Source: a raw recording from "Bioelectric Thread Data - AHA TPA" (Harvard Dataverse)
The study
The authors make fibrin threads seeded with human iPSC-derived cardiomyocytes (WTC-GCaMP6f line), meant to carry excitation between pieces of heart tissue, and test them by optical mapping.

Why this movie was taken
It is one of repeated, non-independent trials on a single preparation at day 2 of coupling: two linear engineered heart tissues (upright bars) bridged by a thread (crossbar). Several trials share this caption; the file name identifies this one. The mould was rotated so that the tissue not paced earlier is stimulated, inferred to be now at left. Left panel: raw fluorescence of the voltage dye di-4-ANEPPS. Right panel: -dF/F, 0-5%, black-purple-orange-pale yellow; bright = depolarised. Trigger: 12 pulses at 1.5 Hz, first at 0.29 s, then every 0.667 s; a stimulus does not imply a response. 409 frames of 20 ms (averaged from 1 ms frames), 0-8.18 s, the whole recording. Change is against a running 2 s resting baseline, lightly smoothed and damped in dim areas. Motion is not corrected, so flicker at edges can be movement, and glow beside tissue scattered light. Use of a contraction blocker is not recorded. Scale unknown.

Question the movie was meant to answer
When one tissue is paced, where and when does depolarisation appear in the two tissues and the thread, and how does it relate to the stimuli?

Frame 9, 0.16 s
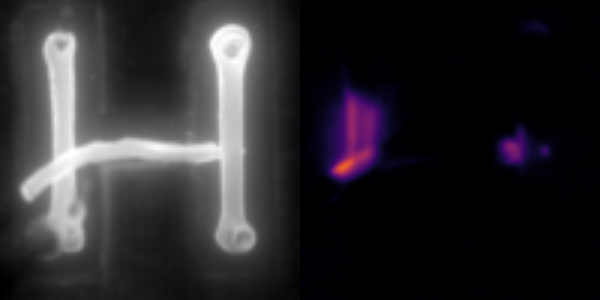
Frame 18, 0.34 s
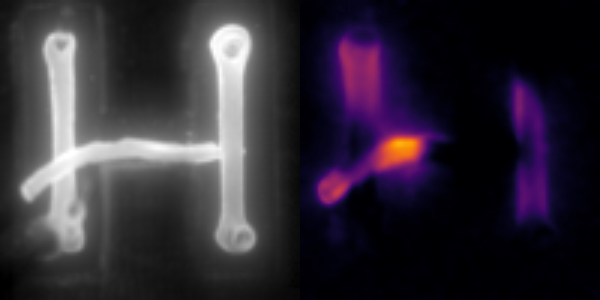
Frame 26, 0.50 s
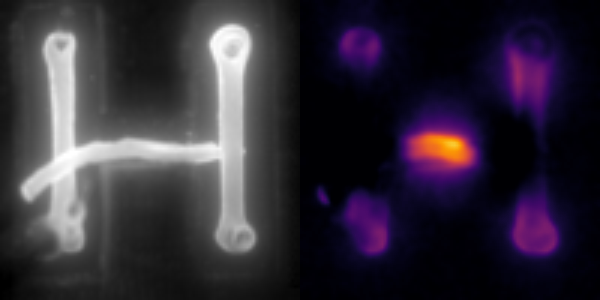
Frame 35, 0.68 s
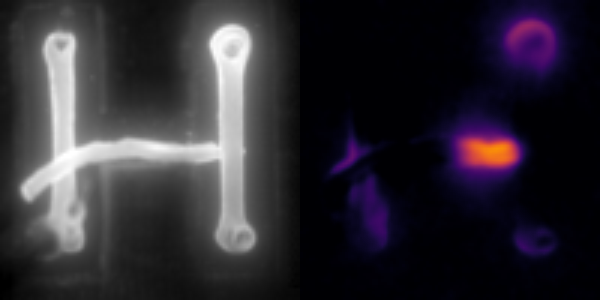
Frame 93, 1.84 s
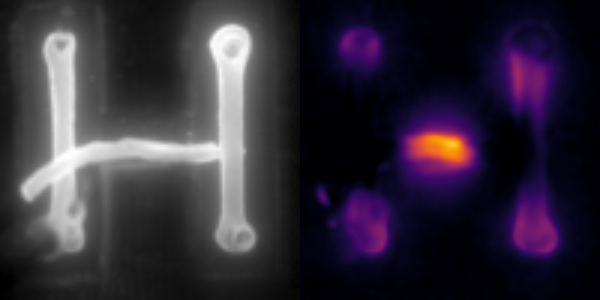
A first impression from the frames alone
The thread first fires on the side of its free stub, not on the bridge side. Seen: at 0.16, 0.22, 4.19 and 8.18 s the strongest early thread signal lies at the strip's outer edge, beside the short free end. The bridge side of the crossing is weaker or later. The strip's outer edge also brightens first and leads the climb, giving a slanted front (2.09, 2.79, 4.19, 4.89 s). Inference: transfer may happen through one small contact near the outer edge. Cable theory offers another reason: a short segment with a sealed end has less tissue to charge, so it can reach threshold before the side loaded by the long bridge. The free stub could then act as a launch pad for the bridge. The notes treat entry as simply spreading both ways. Movement of the thread or uneven focus at the edge could produce part of the pattern.

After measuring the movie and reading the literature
The thread lights up first off-centre, stub side
In one preparation, a thread of heart cells lying across a beating strip fired first at the same off-centre place in all 28 beats timed, and spread both ways from there, probably because the two tissues are better joined on that side, although the join itself was not seen.

First, what is missing: the contact was not imaged, the stub was not trimmed and the strip was never paced from its other end. The cause is therefore inferred, in one preparation and one crossing.

What is seen is firm. A paced strip excites a thread lying obliquely across it, with a short free stub on one side and a long bridge on the other. Timed along the thread, after subtracting beats in which only the strip fired, earliest activity lay inside the overlap, outer of the strip's midline, in 9 of 9 analysed beats here and 19 of 19 in two sister trials. The bridge-side edge followed 36-45 ms later and the stub tip 59-79 ms later. So the first reader was right about the side, but the stub itself is not first: it is lit outward, like the bridge. The strip's slanted front is real but exists below the thread, before the junction.

Could processing make this? Frames are 20 ms averages, lightly smoothed, with a moving baseline, and the view is a flat projection that hides strip under thread. Forward-modelling with 20 ms frames and blur left even contact at the midline and inner contact on the inner side. Removing subtraction or lowering the threshold moved entry by less than 1 px, never past the midline. Motion was at most 0.04 px. Depth remains unknown.

Why off-centre? Transfer is marginal: delay grew from 120 to 178 ms, a beat dropped, and delay reset to 57 ms. In a simple cable, even contact driven by the slanted wave should let the entry drift about 2 px as delay grows; the data move 0.4 px. Contact weighted to the outer half stays fixed. But the weak drift has the sign the slant rival predicts, and no model matches all lags; a pin-point contact fits worse. The stub launch pad fails in the model: stub length scarcely matters.

In reverse, the thread wave reaches the bridge side first, yet the outer strip margin leads in 16 of 16 beats at equal distance from the thread. At equal height this is 14 of 16, with 048 opposed, and above the thread 035 is opposed in 6 of 6. The support is moderate.

The record does not mention an entry site and no paper was found. Delay and missed transfer across young contacts are known, nearest in PMC12787915. What is new is the mapped, fixed, off-centre entry at one engineered crossing. I rate it a new case of a known kind.

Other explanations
1. Slanted strip wave imprinted on broad, even contact (about 0.3). For: the slant has the right sign and roughly the right size; the short-delay model gives s about 14 and an inner lag of 28-34 ms; weak positive entry-delay correlation. Against: predicted 2 px drift with delay is absent in 28 beats, and the reverse-direction outer lead. The slant never changed sign, so the direct test is missing.
2. Free stub as launch pad through low electrical load (about 0.05). For: entry is on the stub side; load matters near block. Against: in the model stub lengths of 4, 13 and 50 px give entry within about 1 px and the same threshold to about 1%; even contact without slant stays at 17.0 with this stub. The real tip fires 59-79 ms after entry. Model is generic; no stub was trimmed.
3. Locally more excitable or thicker thread near the entry (about 0.07). For: would also fix the entry. Against: does not by itself predict the reverse-direction lead, which is modest. Not excluded.
4. Motion, focus, scattered light or processing (about 0.03). For: faint edge lines in blocked beats, threshold choice moves entry by 0.8 px. Against: subtraction moves it about 0.3 px and never past the midline; shift at most 0.04 px.

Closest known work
Nearest opened: PMC12787915 (passages). Same: young contacts between a paced tissue and cells on fibres give long delay and missed beats (46% followed). Differs: single rat cells, no entry site mapped along a crossing, one direction.
PMC12477673 (passages). Same: human engineered tissue in rabbit heart with variable delay (89 ± 50 ms), intermittent and in one preparation Wenckebach-like. Differs: no entry site mapped; authors favour field effects.
PMC12089142 (passages). Same: discrete Purkinje-muscle junctions, transfer set by source-sink match. Differs: native tissue, short delays.
Abstract openings only: PMC6004416 (human cardiomyocytes on fibrin microthreads), PMC10154624 (Purkinje-ventricular delays). End effects: one search found nothing close.
Left as new: only the mapped, fixed, off-centre entry at an engineered thread-strip crossing, in one preparation.

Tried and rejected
- Brightness as a marker of first activation: replaced by upstroke times.
- First cable model failed to propagate in every run; rebuilt on a finer grid. A check includes a control with contact on the inner side, which the same estimator placed correctly at 20.5.
- Single small contact: narrowed to outer-weighted contact, because a 2 px spot overpredicts lags.
- Reverse maps in 10 ms steps were too coarse; replaced by per-beat timing at equal height and equal distance from the thread, which disagree for 048.
- Earlier draft said entry moved under 0.3 px; over all 28 beats it is 0.4 px.

